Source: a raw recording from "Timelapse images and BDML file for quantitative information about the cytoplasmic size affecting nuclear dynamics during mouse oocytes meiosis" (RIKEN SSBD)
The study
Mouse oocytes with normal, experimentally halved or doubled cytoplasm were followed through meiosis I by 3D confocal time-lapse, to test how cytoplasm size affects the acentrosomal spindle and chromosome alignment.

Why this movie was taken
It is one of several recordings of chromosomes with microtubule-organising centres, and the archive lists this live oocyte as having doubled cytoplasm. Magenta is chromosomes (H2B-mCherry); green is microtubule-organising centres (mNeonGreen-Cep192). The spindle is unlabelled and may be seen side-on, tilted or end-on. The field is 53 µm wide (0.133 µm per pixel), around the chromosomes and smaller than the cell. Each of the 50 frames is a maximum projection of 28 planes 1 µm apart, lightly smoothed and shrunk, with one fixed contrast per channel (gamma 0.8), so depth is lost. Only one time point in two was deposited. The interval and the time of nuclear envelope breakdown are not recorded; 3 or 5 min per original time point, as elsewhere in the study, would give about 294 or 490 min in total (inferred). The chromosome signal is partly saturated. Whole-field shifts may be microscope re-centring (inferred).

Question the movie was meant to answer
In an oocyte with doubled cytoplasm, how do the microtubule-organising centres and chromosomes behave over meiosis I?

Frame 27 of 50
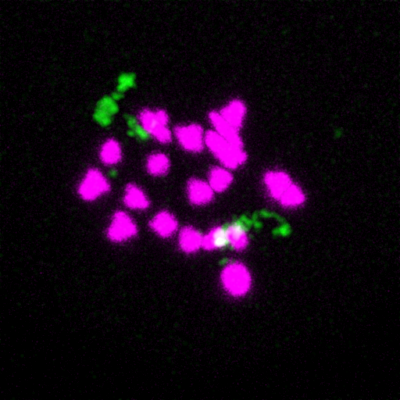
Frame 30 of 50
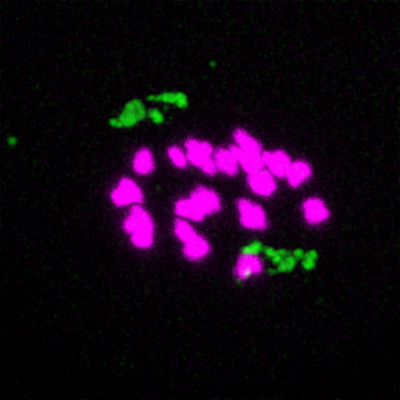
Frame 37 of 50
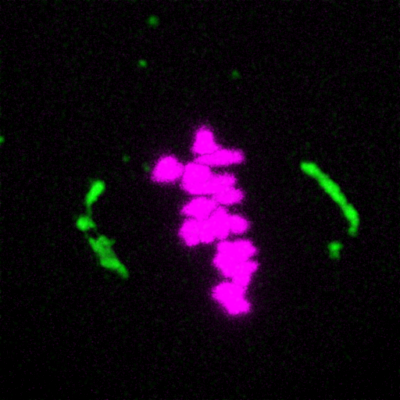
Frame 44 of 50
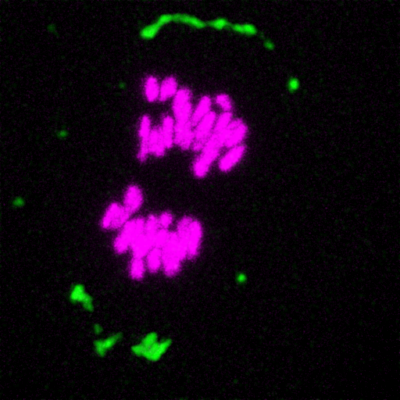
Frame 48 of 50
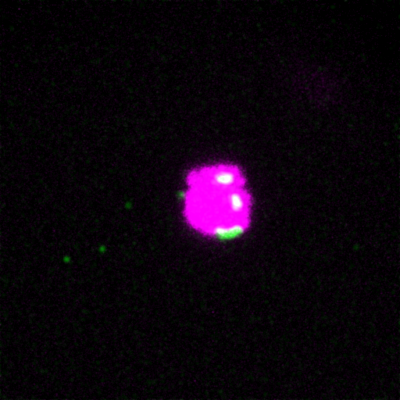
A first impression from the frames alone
The metaphase spindle turns about 130-140° in one direction and stops as anaphase begins. The pole-to-pole axis, followed by the identity of each strip, keeps turning the same way in projection. It turns roughly 20° per frame over frames 34-38 and more slowly on average afterwards. It then moves by less than 10° over frames 41-43 and hardly at all between 43 and 44, when homologues part. The notes described two swings; together they form one persistent rotation, with the plate kept perpendicular to the axis. Random drift would not be expected to hold its direction, so a sustained torque is a possible inference, for example from actin or cytoplasmic flow or a handed spindle-cortex interaction. Whole-oocyte rolling in the dish is the main alternative. The stop at anaphase could reflect cortical anchoring or chance.

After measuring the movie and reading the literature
Egg spindle swings round before chromosomes separate
In one double-sized mouse egg the spindle that separates chromosomes turned about 135 degrees in the image before division, but whether the spindle or the whole egg turned cannot be told, and a similar egg swung both ways, so a steady one-way drive with a timed stop is not shown.

Two tests the claim needs could not be run. No cell outline was recorded, so a turning spindle cannot be separated from a rolling oocyte; and there is no well-sampled normal or halved oocyte, so nothing can be said about cytoplasm size.

A mouse oocyte spindle has no centrosomes or long astral fibres to tie it to the cortex, so its direction before polar body extrusion need not be fixed. The reader claimed that this metaphase spindle turned 130-140° one way and stopped as anaphase began.

What is seen: the axis between the two strips moves from 124° to 260° over frames 33-43, and the separately measured chromosome plate turns 135°. Thresholds hardly matter, and no step exceeds 33°, so the poles were not confused. The movie is a maximum projection, with one time point in two kept. Projected length stays 27-32 µm, leaving an inferred 3D turn of 106-142°; projection could alter the angle but not create the turn.

The interpretation is weaker. Before frame 32 the axis turned 37° the other way. The stop is a single event. Among four other movies, 0 show a one-way turn stopping at anaphase. L3, also doubled, swings about 100° one way and back, in both strips and plate, which argues against fixed handedness. L12 swings about 63° each way but is so tilted that I count it only weakly, and its motion near anaphase cannot settle the stop. L14 stays within 48°. The control is untestable.

Some measurements go against my reading of undirected wandering. Eleven same-sign steps are unlikely without memory (p=0.004 by sign flips, 0.0005 by shuffling). With a step correlation of 0.4-0.6 such a run arises in 5-15% of simulations, but L3 and L14 show little such correlation. A transient torque of unfixed sign is therefore not excluded.

Stray Cep192 foci could in principle reveal rolling, but candidate pairs agree with the spindle in some intervals and disagree in another. I give undirected wandering about 50%, rolling about 35% and a transient torque about 12%. All are inference; no cause was tested.

The record reports no rotation; its paper was not found, so absence there is not shown. The nearest paper opened, PMC6959240, models meiosis-I spindles rotating under random actin pushes; PMC8448345 describes stochastic rotation in meiosis II. What remains new is one measured turn in one oocyte, cause unknown: a real movement with an over-read cause.

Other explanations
Whole-oocyte rolling with microscope re-centring (about 35%): the deciding test, an outline, zona or brightfield landmark, cannot be run here. Stray Cep192 foci give candidate pair angles of +12° against spindle +17° (37-38), +11 against +7 (38-39), but -5 against +33 (36-37), with several alternative pairings. Neither accepted nor excluded.
Transient active torque on the spindle, from actin, flow or cortex, without fixed handedness (about 12%): fits the 11-step run and the low step memory in L3 and L14. No actin, flow or cortex was imaged. A fixed-handed torque is less likely (about 2%, within this figure), given both signs in L3 and the reversal at frame 32.
Mostly tilt/projection (about 3%): pole length, side-on plate and small steps argue against.
Strip swap, registration or splice (<1%); main borders show no blank edges.
Stop as a rule at anaphase: L12 changes by +6, +9, then -12° up to visible anaphase at frame 87, but is tilted; L3 still turns as the record ends (+52° over 70-82) without clear anaphase; L14 fluctuates about ±7° with no stopping event. This gives no support, rather than a firm refutation.

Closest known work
Nearest: PMC6959240 (opened at passages). Mouse meiosis I; its model lets the spindle rotate under randomly distributed actin pushes, with early random motion. Same stage and a force that could turn a spindle; passages read give no measured large turn and no doubled cytoplasm. Left as new: one measured projected turn of about 135° in a doubled oocyte, cause unknown.
PMC8448345 (opened at passages): stochastic spindle rotation in meiosis II anaphase, direction not predetermined. Differs in stage and in the spindle already lying at the cortex.
PMC6168559 (opened at passages): anaphase-I orientation and migration; analysed for size and migration only spindles that kept their orientation. No sustained metaphase turn in passages read.
PMC7125192 (opened at passages): actomyosin forces on the meiosis-I spindle; no rotation in passages read.
PMC6063951 (opened): no match for spindle-rotation words; its abstract concerns bivalents rotating.
PMC7253481 (opened at passages): methods only.

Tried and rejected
Cytoplasmic foci as landmarks for rolling: few, ambiguous links, contradictory angles. Faint background as cell outline: dim lower edge, no usable cell edge. 3D axis from projected length: bounds only, tilt sign unknown. Sign-flip and shuffle tests: significant, but post hoc and assume independent steps; correlated-walk null added. EF control as rate control: intervals too long, spindle end-on. My earlier statements that L12 repeats the large turn clearly and contradicts the stop were too strong: its projected length of about 15-22 µm makes its angles unreliable.

